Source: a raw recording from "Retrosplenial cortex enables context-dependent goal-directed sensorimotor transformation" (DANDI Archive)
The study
Thirsty head-fixed mice learn to lick for water within 1 s of a 3 ms single-whisker deflection, but only while one of two background noises plays; licking after a 10 ms tone is always rewarded. The authors ask how context changes cortical activity between sensation and movement.

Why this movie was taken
It is one of many task recordings, not chosen for its content, and may be uneventful. Awake mouse, left dorsal cortex, widefield through the cleared skull; marker jRGECO1a (brighter = more population calcium; mouse line inferred). Grey dF/F, -1.7% black to +9.9% white, each pixel's 25th percentile subtracted. Anterior right, lateral up, midline at bottom. Approximate atlas positions (x, y %): whisker S1 (36,42), whisker S2 (34,26), tongue/jaw M1 (74,52), whisker M1/M2 (70,81), retrosplenial (43,90). Pink noise (whisker rewarded): 2.9 s whisker deflection, first lick about 3.5 s, water; 12.5 s no-stimulus trial, no lick response; 23.7 s whisker deflection, no lick response. No laser events are listed. 200 frames, 0.15 s each (15 raw averaged), 0-29.85 s; pixels 27.8 µm, picture enlarged 2x. Single cells are not resolved; blood volume, movement and bleaching are uncorrected; other movements are unlisted; the top right corner is outside the brain.

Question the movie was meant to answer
Does cortical brightness change around the whisker deflections, the licking and the no-stimulus trial, and if so where and when?

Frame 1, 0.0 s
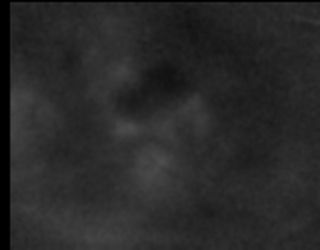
The dorsal cortex of this awake mouse is in a fairly quiet but unevenly active state, 2.9 s before the first whisker deflection. jRGECO1a reports calcium entering neurons as they fire, so each point pools many cell bodies and their neuropil. Whisker input normally travels through brainstem and thalamus to whisker S1, which excites S2 and whisker motor cortex within tens of milliseconds. Tongue/jaw motor cortex, with subcortical circuits, helps drive licking. Pink noise is playing, so a deflection should be worth a lick, and the experiment asks how that context shapes the steps between touch and movement.

Most of the cortex now sits near its own low baseline. Whisker S1 and the cortex just anterolateral to it are among the dimmest areas, so the barrel field shows no strong population activity before the stimulus. Modestly raised calcium, perhaps 1–2%, lies along the medial border of whisker S1 and in more medial cortex, probably trunk and limb somatosensory territory, with weaker signal toward the posterior edge and retrosplenial cortex. This patchwork could be spontaneous activity or small body movements, though uncorrected blood volume may contribute. Tongue/jaw M1 is not selectively active, consistent with no licking yet.

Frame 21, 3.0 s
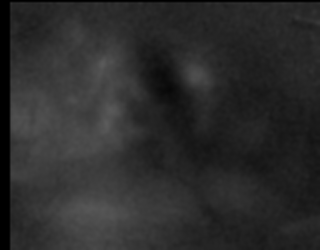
Small patches of dorsal cortex fall silent and become active again on their own before the touch, so any early whisker response sits on a shifting background. From about 0.9 to 1.5 s, calcium drops more than about 1.5% below baseline in posterior cortex, probably visual/parietal, and at 1.1 s also near retrosplenial cortex. Both areas then recover; synchronous pauses in firing, as in quiet wakefulness, could explain this. The barrel field brightens without a listed stimulus from 2.0 s, peaks in its anterolateral part near 2.5% at 2.3 s and has faded by 2.6 s, while orofacial cortex beside it sinks below the display floor.

Just after the 2.9 s deflection, two small foci at whisker S1 and S2 step up together to roughly 2% within 0.15 s. Thalamic input driving S1 and then S2 fits. Posterior and medial cortex rise too, and the 2.3 s surge was similar in size, but that surge lay anterolateral to these sites and no earlier moment shows S1 and S2 stepping together, so an evoked touch response is likely. A third focus, in probable mouth/nose cortex, was already active at 2.9 s and need not be evoked. Whisker motor cortex shows at most a faint rise, and tongue/jaw M1 remains low before the first lick.

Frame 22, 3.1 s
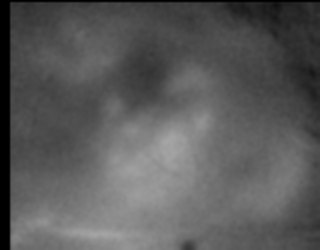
Within about 0.15 s, activity spreads through medial sensorimotor and frontal cortex, roughly 0.25 s after the touch and before the first listed lick. Calcium rises from near baseline to about 5% between whisker S1 and whisker motor cortex, probably in limb and trunk somatosensory cortex and adjoining motor areas. Whisker M1/M2 and tongue/jaw M1 reach about 3%, with a stronger arc in frontal cortex just ahead of them. Whisker S1 reaches only about 3%, while posterior visual cortex scarcely changes.

The small foci near S1 and S2 came first, so whisker input driving a wider sensorimotor response fits better now, and this rise clearly exceeds the 2.0 s fluctuation. The limb-territory peak suggests a startle or body movement, perhaps alongside lick preparation; one trial cannot separate these. Blood volume changes too slowly for most of this jump, but the sharp strip near the midline may be brain or vessel movement.

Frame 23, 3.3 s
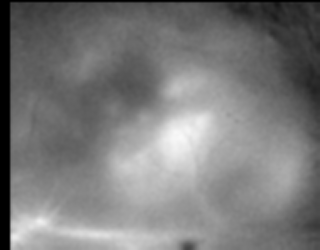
Activity is now concentrating in body and face sensorimotor cortex rather than in the barrel field, roughly 0.4 s after the touch and just before the listed lick. Calcium climbs to about 9% anteromedial to whisker S1, probably forelimb somatosensory cortex and adjoining motor cortex, while the likely trunk/hindlimb territory behind it rises less. A separate focus lateral to that peak, probably mouth/nose somatosensory cortex, reaches about 6%. Tongue/jaw M1 rises to roughly 5% without a peak of its own, and frontal cortex also strengthens. Whisker S1 and S2 gain little, and visual/parietal cortex stays low.

This pattern fits a developing movement better than continued whisker input: limb and face areas could be receiving motor commands together with touch and proprioceptive feedback. Jaw opening or postural adjustment can precede lick contact, but neither is recorded here. The sharper streaks near retrosplenial cortex probably reflect vessel displacement, which also suggests movement and may inflate some signals.

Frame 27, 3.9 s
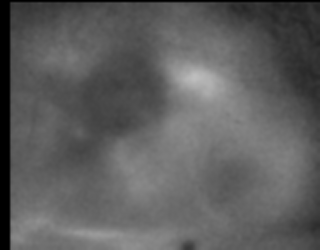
Around the first lick, activity shifts from limb toward mouth cortex, then falls across the dorsal cortex. Probable forelimb cortex peaks near 10% at 3.5 s. By 3.6 s the probable mouth/nose somatosensory focus has climbed to about 9%, while tongue/jaw M1 joins a broad band at roughly 6%. By 3.9 s forelimb calcium is near 4%, but the mouth focus still holds 6–7%. Tongue, lip and water contact, with ongoing licking, would explain this late, lasting face signal; it was already rising before the listed lick, so jaw opening may have contributed.

A posterolateral patch, probably auditory cortex, briefly brightens at 3.6 s, perhaps driven by valve or licking sounds. Whisker S1 instead sinks to about 1.5%, and cortex beside whisker M1/M2 remains a local low, which argues against sustained whisker drive. The widespread fall over 0.3 s suggests firing dropped sharply, though rising blood volume could begin to deepen it by absorbing light.

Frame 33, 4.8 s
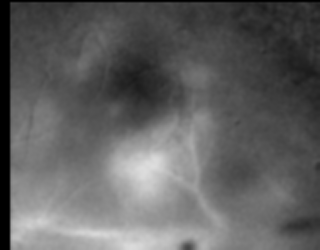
The cortex now switches from mouth-related to body-related activity, about 1 s after the first lick. The probable mouth/nose somatosensory focus stays at roughly 6% until 4.2 s, then fades to about 3%, while tongue/jaw M1 and frontal cortex fall to about 2%. Waning tongue and lip contact as drinking slows would fit, though only the first lick is listed.

Between 4.3 and 4.5 s, probable trunk/hindlimb cortex jumps from about 3% to 6%, then reaches roughly 8% by 4.8 s, with weaker forelimb involvement and a broad medial and retrosplenial rise. This onset is too abrupt for blood volume alone; a postural shift or hindlimb movement, with its touch and proprioceptive feedback, is probable. The anterolateral barrel field sinks to about zero, perhaps from reduced firing or blood absorption.

A branching vessel leading toward the midline brightens gradually from 4.1 s, possibly as better-oxygenated venous blood absorbs less light, so slow changes are now partly vascular.

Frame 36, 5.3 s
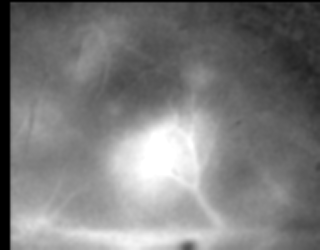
A second, stronger burst now recruits the body-related cortex, most likely from another postural or limb movement, since no stimulus is listed here. From 4.8 to 5.1 s the probable trunk/hindlimb activity wanes slightly at its edges while a small focus persists at its anterior border at roughly 8–9%. Within the next 0.15 s, calcium jumps beyond the 9.9% display limit there and across much of probable forelimb cortex, so the true peak is hidden. Such a fast, shared rise fits limb motor commands arriving with touch and proprioceptive feedback, and is too abrupt for blood volume alone.

The probable mouth/nose focus stays near 3–4% and tongue/jaw M1 reaches only about 3%, so renewed vigorous licking is an unlikely main cause. The anterolateral barrel field climbs from about zero to 1–2%, starting by 5.1 s, before the burst; returning activity or easing blood absorption could explain it. Retrosplenial and midline signal dips, then rebounds with the burst, perhaps partly through vessel movement.

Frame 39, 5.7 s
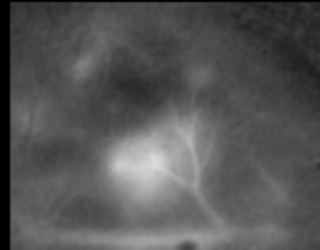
The second body-related burst peaks and then weakens unevenly, with probable forelimb cortex losing much more activity than trunk/hindlimb cortex. At 5.4 s calcium still exceeds the display limit over nearly the same area as 0.15 s earlier, so both limb territories seem to be recruited together, and the clipped peak hides any finer order. The forelimb signal then drops to about 5% by 5.7 s, while the trunk/hindlimb zone and its anterior border hold roughly 7–8%. A brief limb movement followed by longer postural or hindlimb feedback could explain this. jRGECO1a loses half its signal in roughly 0.4 s after a stimulus in mouse visual cortex (PMC4846379), so firing in forelimb cortex probably fell sharply soon after 5.4 s.

The mouth/nose focus fades to about 3% and tongue/jaw M1 to roughly 2%, again giving no sign of renewed vigorous licking. The barrel field returns near zero, so its small rise was transient. Posterior and retrosplenial cortex dim too; a widespread fall in arousal-linked activity or increased blood absorption may contribute. A small posterolateral patch, perhaps auditory cortex, stays near 4% as its surroundings fade.

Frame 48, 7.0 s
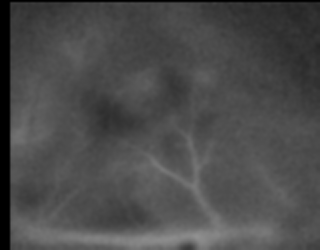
Trunk/hindlimb cortex stays active in pulses for nearly another second, then quietens. Its calcium regains roughly 9% by 5.9–6.0 s, dips to about 6% at 6.2 s and rebounds to about 8% at 6.3 s, before dropping to about 6% at 6.6 s, 4% at 6.8 s and 2% by 7.0 s. Repeated postural or hindlimb movements that then stop would fit, with motor commands and body feedback ending together. The dip is milder elsewhere, so a shared vascular or motion component is possible.

Local lows, near zero, appear in visual/parietal cortex at 6.6 s, then in posteromedial cortex and posterior whisker S1 by 6.9–7.0 s; brief pauses in firing like those before the touch could explain them. The anterolateral barrel field instead recovers to about 2%. Mouth and tongue/jaw cortex stay low, giving no sign of vigorous licking. The draining veins outlast the neural patch, supporting a slow vascular contribution to their signal.

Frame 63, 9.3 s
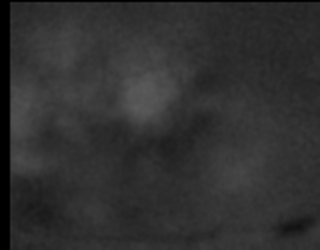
The dorsal cortex settles into a quiet state in which small populations fall silent and reactivate on their own. Visual/parietal cortex, near 3% at 7.4 s, drops to about zero within 0.15 s, reaches roughly 1% below baseline by 7.8 s, then recovers from 8.1 s and overshoots to 3–4% by 8.4 s. The earlier low in posterior whisker S1 had largely cleared first, so this looks like a new local pause in firing followed by reactivation; it is too abrupt for blood absorption and resembles the lows before the touch.

Active foci then come and go: anterolateral barrel field at 8.1 s (about 3%), probable mouth/nose cortex by 9.0 s (about 3%), and barrel field again at 9.3 s (about 2.5%). No stimulus is listed, so spontaneous firing or self-generated whisking and facial movement could drive them. Their size matches the foci seen just after the 2.9 s deflection, but they appear singly and away from the whisker S1 and S2 sites, so they do not reproduce that paired step.

The midline sinus and its draining veins fade over about 2 s, mostly after 8.1 s, as expected if the blood-flow response to the body-related activity is ending. That probably adds to the general dimming toward baseline.

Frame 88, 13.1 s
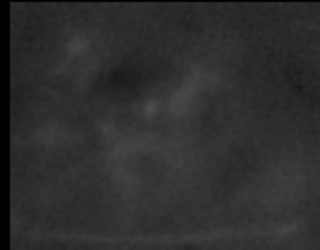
A large spontaneous burst now engages several sensory areas and is over before the 12.5 s no-stimulus trial. By 9.9 s the anterolateral barrel field has roughly doubled to above 4%, with a weaker focus near anterolateral motor cortex. Self-generated whisking or facial movement, or sensory–motor coupling, could explain this pairing. Probable visual cortex builds alongside to about 5% by 10.2 s and outlasts the barrel field. Mouth/nose and retrosplenial cortex have joined by then, at roughly 3–4%.

Retrosplenial cortex then falls silent by 11.1 s, below the display floor. A smaller burst of about 2% pairs visual cortex with the barrel field at 11.9–12.2 s, and visual cortex drops below the floor as the trial begins at 12.4 s. Both lows have recovered by 13.1 s, which fits pauses in firing after shared excitation better than slow blood absorption. The midline sinus rises by less than 1%, together with its surroundings, so no clear blood-flow response follows.

At 13.1 s, 0.6 s into the trial, limb, mouth and tongue/jaw cortex stay within about 1% of baseline, whereas they were near their peak at that delay after the touch. That fits the absence of licking.

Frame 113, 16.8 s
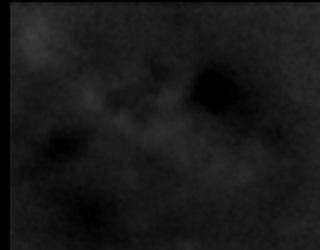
After the no-stimulus trial passes without a limb or mouth response, auditory and visual cortex alternate between bursts and silences. Probable auditory cortex reaches about 3% at 14.1 s and is near baseline by 15.0 s. In between, visual/parietal and retrosplenial cortex drop below the display floor at 14.7 s, and visual/parietal cortex then rebounds to about 3% at 15.3 s. Auditory cortex climbs to nearly 5% at 15.8–15.9 s, about 3 s after trial onset, returns to that level at 16.4 s and fades by 16.8 s. This on-off pattern suggests repeated neural activity, either spontaneous or sound-driven, though no tone is listed and the noise is continuous.

As auditory cortex fires, visual/parietal cortex and the posterior part of whisker S1 fall towards −1.5%, with a weaker low near retrosplenial cortex, perhaps through withdrawn excitation or local inhibition. They largely recover by 16.2 s, when probable mouth/nose cortex peaks near 3%. That focus then drops below the display floor by 16.8 s, so a brief excitation is followed by a near-synchronous pause in firing. Tongue/jaw M1 stays low, arguing against vigorous licking. The sharp local reversals favour neural changes over blood absorption.

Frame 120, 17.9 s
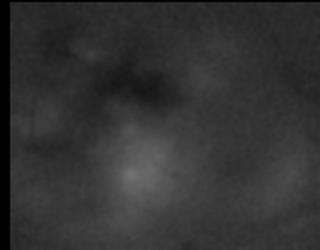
Excitation passes through a series of sensory areas in about 1 s and ends in body cortex, with no listed stimulus. Whisker S1 fires first, reaching 1–2% at 17.0 s while mouth/nose cortex is still silent, and stays active as others join. By 17.4 s the probable mouth/nose focus rebounds to about 3%, and probable visual cortex peaks slightly later, near 2.5% at 17.6 s. Face cortex then drops quickly. The anterolateral barrel field and S2 border fall to roughly −1.5% at 17.7 s, so excitation again gives way to a local pause in firing.

Probable trunk/hindlimb cortex was a local low at 17.4 s but reaches about 3% by 17.9 s, with a weak frontal rise. This onset is too fast for blood volume, and whisking or facial movement followed by a postural shift could explain the order. Streaks near the anterior midline at 17.4–17.6 s hint at movement. The burst is well below those at 4.8–6.3 s, and tongue/jaw M1 shows no distinct focus, giving no sign of vigorous licking.

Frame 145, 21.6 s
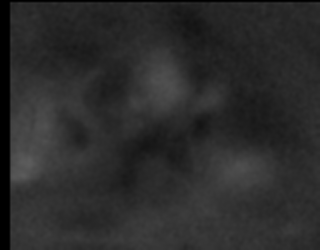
The body-cortex burst ends and dorsal cortex passes through a widespread lull, then activity restarts in posterolateral sensory cortex without a listed stimulus. Trunk/hindlimb calcium falls below 1% by 18.5 s, when posteromedial cortex near retrosplenial drops to roughly −1.3%. It has recovered by 19.1 s, again suggesting a pause in local firing. A barrel-field focus and a broad patch of limb cortex then rise to about 1.5%, and by 19.8 s most areas sit at or below baseline, perhaps a brief low-excitability state.

Probable auditory cortex reaches 3.6% at 20.4 s and about 4.5% at 20.7 s, close to its strongest burst after the no-stimulus trial. An unlisted sound or spontaneous firing could start it. Probable visual cortex follows at about 2.5% by 21.0 s as auditory activity falls, drops to about −1.3% in part at 21.3 s and is active again by 21.6 s, which may reflect excitation and pauses passing between connected areas.

The anterolateral barrel field now reaches about 2%, together with a focus near anterolateral motor cortex. Whisking or facial movement could link them, but neither is touch-evoked: the next deflection is 2.1 s away.

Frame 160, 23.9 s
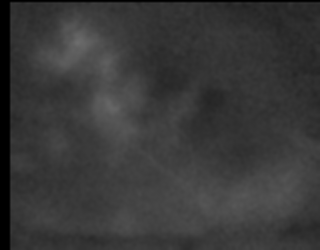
The second whisker deflection, at 23.7 s, is followed by a touch response in whisker S1 and S2, which step up together by about 2% within 0.15 s. By 23.9 s whisker S1 holds a focus near 2.7%, beside similar activity near S2, with a broader rise to nearly 2% in whisker M1/M2 and medial frontal cortex. The first touch produced the same paired step, and no unstimulated moment so far shows one as large. In other whisker tasks, too, a deflection evokes focal responses in S1 and S2 (PMC8285666). Limb and tongue/jaw cortex stay near 1%; they were also low just after the first touch, so this does not yet tell lick from no lick.

This touch meets cortex recovering from large state changes. From 21.8 to 22.2 s lateral orofacial sensorimotor cortex and the anterolateral barrel field drop below the display floor in the largest silence so far, probably a synchronous pause. Visual/parietal, posteromedial and retrosplenial cortex reach roughly 3–4% at 22.2–22.4 s, then nearly everything falls quiet by 22.8 s.

Auditory cortex restarts at 23.4 s but fades to about 0.4% by 23.7 s, then returns to nearly 3% with the touch, so this second rise may be evoked, perhaps partly by stimulus sound.

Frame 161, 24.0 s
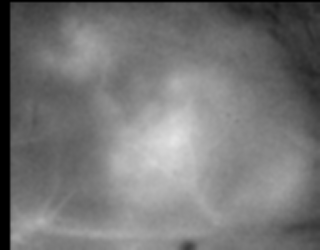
Body cortex now surges about 0.3 s after the second touch, although this trial has no lick response. Within 0.15 s, calcium in probable forelimb and adjoining trunk/hindlimb cortex jumps from about 1% to 6–8%, between the first trial's forelimb levels at slightly shorter and longer delays (about 5% and 9%). Touch may have triggered a startle or postural movement, with motor commands and body feedback firing together. A surge like this therefore does not by itself predict a lick.

The probable mouth/nose focus reaches about 6% and the frontal arc about 5%. Whisker M1/M2 and tongue/jaw M1 rise to nearly 5% without distinct peaks, so facial movement or suppressed lick preparation is possible. Whisker S1 also climbs to about 5% but loses its separate focus, suggesting that local touch activity has merged into a wider response. Visual cortex rises least. The rise is too abrupt for blood volume, but sharp streaks at the midline and its vessels suggest brain movement that may inflate it.

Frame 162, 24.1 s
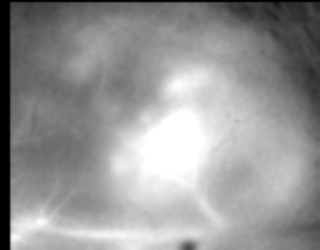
About 0.4 s after the second touch, forelimb and face cortex intensify together, so this probably reflects a real movement spreading across body parts rather than continuing whisker input. Probable forelimb and adjoining sensorimotor calcium passes the 9.9% display limit, hiding its peak, and the probable mouth/nose focus jumps from about 6% to 9–10%. Tongue/jaw M1 and the frontal arc reach about 7%, still without a distinct tongue/jaw peak. Whisker S1 stays near 5% and probable auditory cortex fades slightly, so the drive is selective, not a uniform brightening.

Startle, grooming-like limb movement or jaw movement without registered spout contact could recruit these motor areas and their sensory feedback. Because the mouth signal now matches the rewarded trial without a lick response, the 3.9 s note relied too readily on licking and water contact to explain its size. Brighter midline and vessel streaks suggest brain movement that may add to the signal.

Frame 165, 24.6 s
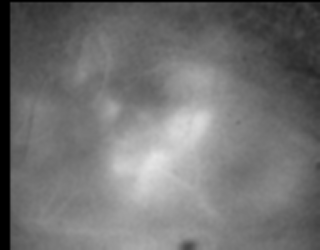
The movement-related burst is now ending, and face and frontal motor cortex fall before body cortex. Probable forelimb calcium stays beyond the display limit at 24.3 s, though over a smaller area, then drops to about 8% by 24.6 s. The mouth/nose focus falls from about 8–9% to 5% in the last 0.15 s, and tongue/jaw M1 halves from about 7% to 3–4%. Trunk/hindlimb cortex and its anterior border still hold about 8%, so lasting postural or limb feedback is probable.

In the rewarded trial the reverse held 1 s after touch: mouth cortex stayed at 6–7% while forelimb fell to 4%. Peak mouth activity did not separate the trials, but its persistence might, as expected if licking and water contact sustain it.

A small whisker S1 focus climbs to about 5% by 24.6 s as its anterolateral neighbours fade to 2–3%. At 0.9 s this is too late for the direct response to a 3 ms touch; whisking could drive it. Fading midline streaks suggest that brain movement is settling.

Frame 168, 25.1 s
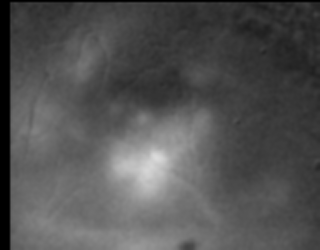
Activity retreats toward trunk/hindlimb cortex, 1.4 s after the second touch, probably because a limb and face movement has eased while postural or hindlimb feedback continues. Forelimb calcium falls mostly by 24.8 s and then holds near 5%, with a small anterior focus. Trunk/hindlimb cortex still holds about 8%, and its anterior border regains strength by 25.1 s. Since jRGECO1a decays over a few hundred milliseconds, this plateau needs continued firing.

The mouth/nose focus drops to about 2% and tongue/jaw M1 to nearly 1%. At this delay in the rewarded trial mouth cortex was still at 5–6%, which strengthens the idea that licking and water contact prolong its activity, although this is one trial of each kind.

The late whisker S1 focus fades as a neighbour just anteromedial peaks near 5% at 24.8 s, perhaps from whisking. Visual cortex rises briefly to about 5% then too. The anterolateral barrel field sinks below 1%, through reduced firing or blood absorption, as after the first trial.

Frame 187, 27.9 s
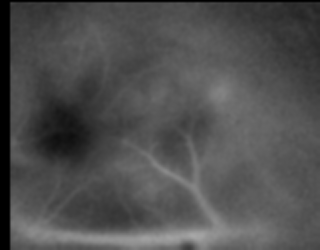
Trunk/hindlimb cortex keeps firing until about 27.4 s, then shuts down quickly, probably as a long postural or hindlimb movement ends. Its calcium strengthens from about 8% to over 9% at 25.9 s, when probable forelimb cortex rejoins at nearly 8%. Forelimb activity then retreats to about 5% by 27.0 s, while the body patch keeps growing and is strongest at 27.2–27.3 s, at the display limit. It then drops from near 9% to 2–3% by 27.9 s. That fall suggests near-complete loss of extra firing, given the sensor's own decay.

Probable auditory cortex strengthens from about 4% to nearly 6% by 27.3 s, then fades alongside. Visual/parietal cortex falls to roughly −1%, a probable pause like the one after the first body burst, while a mouth/nose focus reaches about 4%.

The midline sinus and its veins brighten gradually, peak near 27.0 s and outlast the neural patch, as expected of a delayed rise in oxygenated venous blood.

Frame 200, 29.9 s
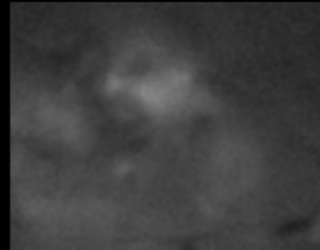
Visual/parietal cortex goes through its broadest silence so far and then rebounds, as a neuronal down-state would, while sensory cortex restarts without a listed stimulus. The low seen at 27.9 s widens by 28.2 s, dropping below the display floor and reaching toward retrosplenial cortex. Most of it recovers by 28.5 s and it overshoots to more than 3% by 28.8 s, a level it holds until 29.4 s. This is too fast for blood absorption, and withdrawn excitation after the body burst may have contributed.

The mouth/nose focus peaks above 4% at 28.5 s, fades, then returns at 29.3 s with the barrel field. By 29.9 s it has weakened, while the anterolateral barrel field holds about 4%, after a focus near the S1–S2 border at 29.4 s. Self-generated whisking could explain this. These foci match or exceed those after both deflections in size, but they build on a raised background and lack the abrupt paired S1–S2 step, so they do not undo the case for touch responses. Limb cortex stays quiet.

The sinus and its veins fade over about 1.5 s, as after the first body burst, consistent with a delayed blood-flow response ending.

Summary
Whisker touch normally reaches S1 through the thalamus, then S2 and whisker motor cortex; licking recruits orofacial and motor circuits. Here those pathways act on constantly changing spontaneous activity. After the 2.9 s touch, S1 and S2 step up together by about 2% by 3.0 s. By 3.1 s activity spreads through limb, frontal and tongue/jaw cortex, followed by peaks in probable forelimb (3.5 s) and mouth cortex (3.6 s) around the first lick. Trunk/hindlimb bursts follow at about 4.5–6.6 s, probably combining movement commands and body feedback. Local bursts and silences then alternate, including a large sensory burst at 9.9–10.5 s and the largest silence, in orofacial cortex, at 21.8–22.2 s; the no-stimulus trial changes little. The 23.7 s touch again gives paired S1/S2 foci (23.9 s), then a limb and mouth surge at least as strong (24.0–24.3 s) despite no lick response, and prolonged trunk/hindlimb activity until 27.4 s. Brightening draining veins outlast the body bursts, as expected of delayed blood flow. Visual/parietal cortex falls silent, then rebounds by 28.8 s.

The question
Largely answered. S1 and S2 brighten together right after both touches (3.0 and 23.9 s). No unstimulated moment here shows so large a paired step, and four deflections in other recordings, from this mouse and two others, repeat it. Single spontaneous foci can be as bright, so size alone is no proof. A much larger rise follows, strongest in probable forelimb and mouth cortex (3.1–3.6 and 24.0–24.3 s); tongue/jaw M1 and anterolateral motor cortex join without their own peaks. The unlicked touch gives a similar surge, so it does not isolate licking. Mouth activity lasts longer in the licked trial, about 6% against 2% at 1.2 s after touch. The no-stimulus trial shows no surge. Pink noise marks the rewarded context throughout, so context effects cannot be judged. Movement, blood and 0.15 s averaging limit the rest.

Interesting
1. Trunk/hindlimb cortex fires long after both touches, with or without a lick (4.5–6.6, 24.6–27.4 s). This could reflect postural adjustment or delayed arousal. I am confident of the activity, less so of the cause. Body video or paw-force sensors, compared with spontaneous movements, would test it.

2. Whole territories fall below baseline for a few tenths of a second: orofacial cortex (21.8–22.2 s) and visual/parietal cortex (1.1, 7.8, 28.2 s). Local down-states are likely; a calcium-insensitive control clip shows only far smaller local jumps. Visual lows follow both body bursts but also occur without one, so that link is weak. Laminar electrodes with pupil tracking could show whether firing pauses.

3. Mouth cortex may track drinking rather than licking. In another recording of this mouse it held about 6.5% roughly 1.2 s after touch in a rewarded trial, but 3.5% after an unrewarded lick. Confidence is low with so few trials. Tongue video with water omitted at random would separate lick count from water contact.

